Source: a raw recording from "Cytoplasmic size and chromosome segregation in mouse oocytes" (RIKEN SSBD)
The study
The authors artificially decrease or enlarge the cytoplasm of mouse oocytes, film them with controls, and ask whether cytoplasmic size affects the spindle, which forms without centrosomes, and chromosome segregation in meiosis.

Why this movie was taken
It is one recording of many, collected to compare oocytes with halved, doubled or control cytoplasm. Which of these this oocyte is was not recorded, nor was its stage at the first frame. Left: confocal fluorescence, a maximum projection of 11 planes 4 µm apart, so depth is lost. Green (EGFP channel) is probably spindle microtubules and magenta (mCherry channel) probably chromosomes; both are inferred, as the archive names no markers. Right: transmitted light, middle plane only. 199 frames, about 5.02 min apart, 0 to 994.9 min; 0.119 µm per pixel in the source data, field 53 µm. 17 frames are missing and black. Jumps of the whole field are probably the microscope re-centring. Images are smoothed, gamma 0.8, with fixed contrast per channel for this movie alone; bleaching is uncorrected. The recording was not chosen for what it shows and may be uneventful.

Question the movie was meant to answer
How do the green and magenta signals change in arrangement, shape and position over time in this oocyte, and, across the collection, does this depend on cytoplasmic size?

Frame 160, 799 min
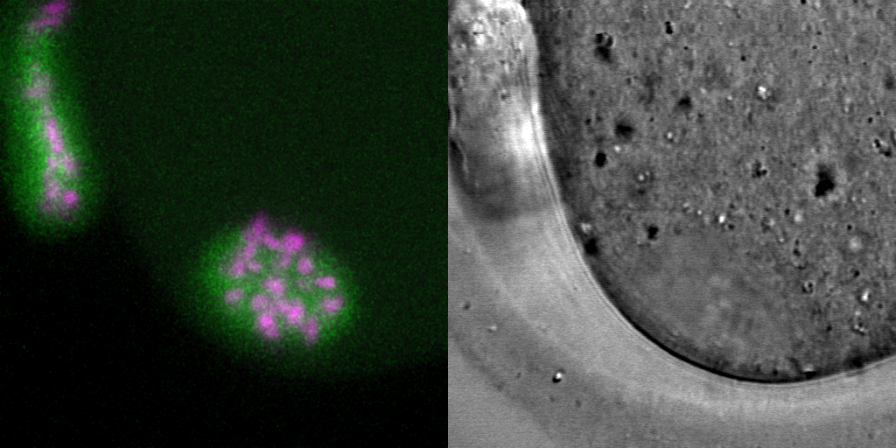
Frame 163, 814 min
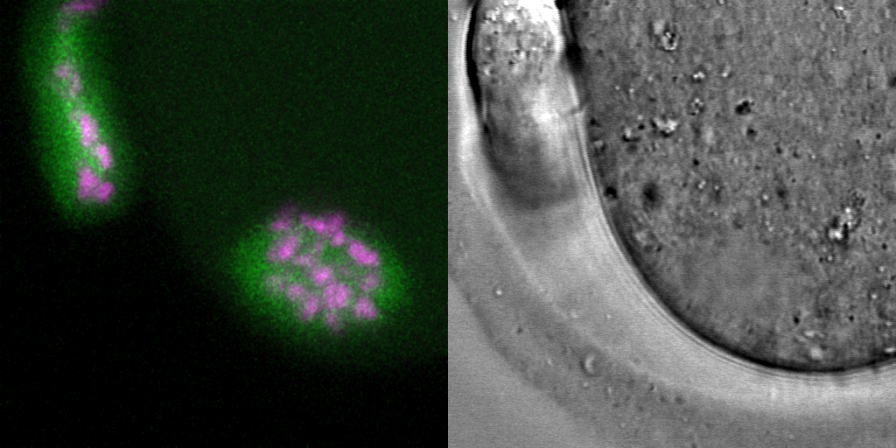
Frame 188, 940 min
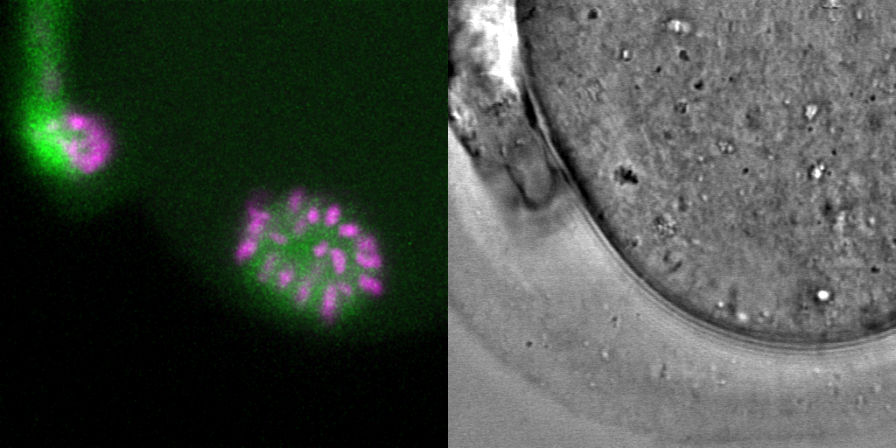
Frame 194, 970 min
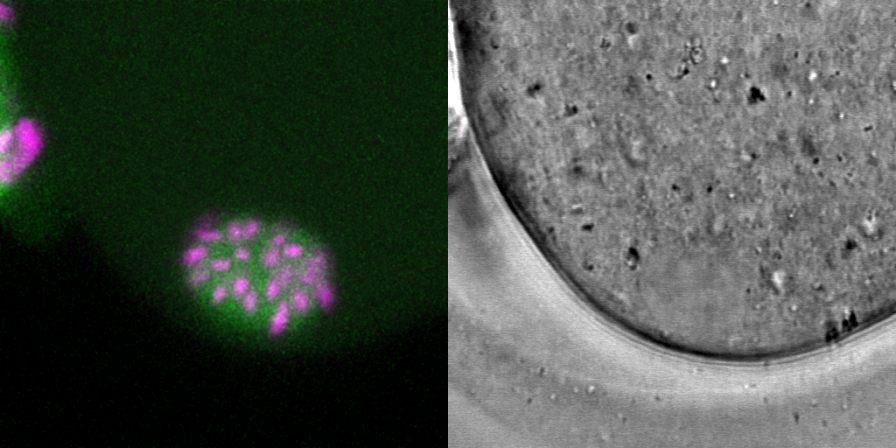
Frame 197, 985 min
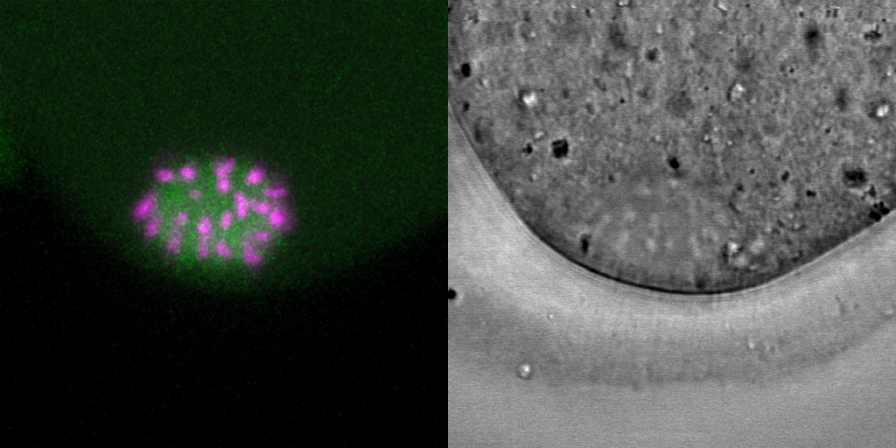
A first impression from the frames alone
The polar body reorganises hours after extrusion: microtubules condense and condensed chromosomes gather into a ring at one end, like a delayed anaphase. Seen: the polar-body chromosomes are strung along the cell at 814 min. The microtubule-marker signal beside them then brightens into a narrow band. By 935-940 min a compact group of condensed bodies, ring-like with a paler centre, caps the end nearest the oocyte spindle, with faint chromatin trailing back. A second mass at the far end is glimpsed at 970 min. The oocyte's own dyads stay arrested. Inference: the polar body may have left an M-phase-like state and tried an anaphase II-like split while its sister oocyte held arrest. The cap resembles the anaphase I chromosome ring at 482 min. Degeneration, or one string of chromosomes collapsing to one end, remains possible, and the far end leaves the field.

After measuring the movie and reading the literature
Polar body chromosomes gather at one end
In one of four mouse eggs examined, most of the first polar body's strung-out chromosomes gathered into a ring-like clump at one end about eight hours after the first division began, without the even split that a second division should give; why this happened is untested.

Tests that could not be run come first: there is no death marker, no Cdk1 or cyclin readout, no kinetochore marker and no z-stack, so the cause is untested and sister separation cannot be seen.

The mouse oocyte begins anaphase I at about 442 min (frame 89). Its polar body, flat against the oocyte, keeps condensed chromosomes for hours. The three other polar bodies opened do likewise, two with a metaphase plate.

The gathering is seen in 1 of 4 polar bodies. From about frame 163 the EGFP concentrates (98th percentile 144 at frame 160, 247 at 191; oocyte spindle 92-120), and the chromosome string shortens (80% of near-end signal within 12.3 um, then 6.5 um). A cap, often ring-like, results.

An anaphase fits poorly. Anaphase I in the same movie shows a clear halving (1136, then 614 + 495), whereas near-end signal goes from 420-460 to 465-523, with ordinary variation of 5-10%. The far cluster is already apart at 613 min, holds about 16% of polar-body signal, and does not move away from the near tip during the gathering. EGFP forms one blob behind the cap.

Collapse in a degenerating polar body is my preferred cause, at about 50%. The far end becomes granular, and near-end transmitted-light texture jumps from 8.7-11.8 to 15.7-19.0 as the ring appears, with the oocyte steady. Measurements against it: the near part does not shrink, EGFP is retained, and a focus change could give the texture jump. Exit from M phase without segregation is the main rival.

Could the projection have produced it? Not the shortening before frame 184 or the EGFP concentration, which are gradual. Partly, perhaps, the ring: the oocyte plate turns between frames 184 and 186, and 185 is missing. The oocyte's own chromosome signal doubles in the same measure, so a hidden halving is unlikely but not excluded. Also against me, the far cluster drifted from about 20 to 25 um before the gathering. Saturation clips the late EGFP peak, and the far end leaves the field.

Only L26 reaches the onset delay, still in metaphase at about 447 min; none reaches the cap's 487 min. The source paper could not be opened; its abstract does not treat polar-body fate. The nearest paper opened says polar bodies are destined to degenerate. What is left is a description of one event in one cell.

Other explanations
1) M-phase exit or spindle collapse to one pole without sister separation (about 28%). For: compact cap on one bright microtubule focus; EGFP also brightens at anaphase I (110 at frame 88, up to 222 by 96). Against: EGFP brightness is not specific (L17 PB 132-189 with its chromosomes still on the spindle). It can accompany degeneration.
2) Delayed anaphase II-like split (about 10%). For: ring, EGFP brightening, slow far-cluster drift before the gathering. Against: no halving, far cluster about 16% and much older, no elongation during the event, no midzone seen. Not excluded, because projected sums can be off by 2x and the far end leaves the field.
3) Change of view, a string seen end-on (about 11%). For: oocyte plate turns at 184-186 and the PB bends. Against: shortening from 12.3 to 9.0 um and EGFP concentration come before frame 184.
4) Display or bleaching artefact (under 1%): the oocyte spindle in the same frames does not brighten in EGFP.

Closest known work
Nearest opened: PMC3179692 (passages): mouse polar-body extrusion; states that polar bodies are destined for apoptosis or degeneration. Same: expected fate. Left as new: the live description, in one cell, of chromosomes and microtubules gathering at one end of a first polar body.
PMC6168559 (opened, passages): live imaging of meiosis I and polar-body extrusion; the passages read do not follow the polar body for hours.
PMC7125192 (opened, passages): chromosome imaging through first polar-body extrusion; the passages read do not cover polar-body fate.
PMC3149067 (not opened; opening of abstract): chromatid scattering after long metaphase arrest, a distant analogue.
No paper found showing this gathering; searches match titles and abstracts only.

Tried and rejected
Equal anaphase split (near-end mCherry does not halve; control is anaphase I). Far mass as a product of the event (a far cluster is there from 613 min). Display or bleaching (oocyte spindle steady). Brightness as proof of M-phase exit (L17). Cell shrinkage, claimed in my first draft: the near outline does not shrink measurably, so it is dropped; whole-PB area is unusable because the cell is cut by the field edge. Chromosome counts in the ring (overlap). Totals at frames 192-194 (PB cut by the edge).

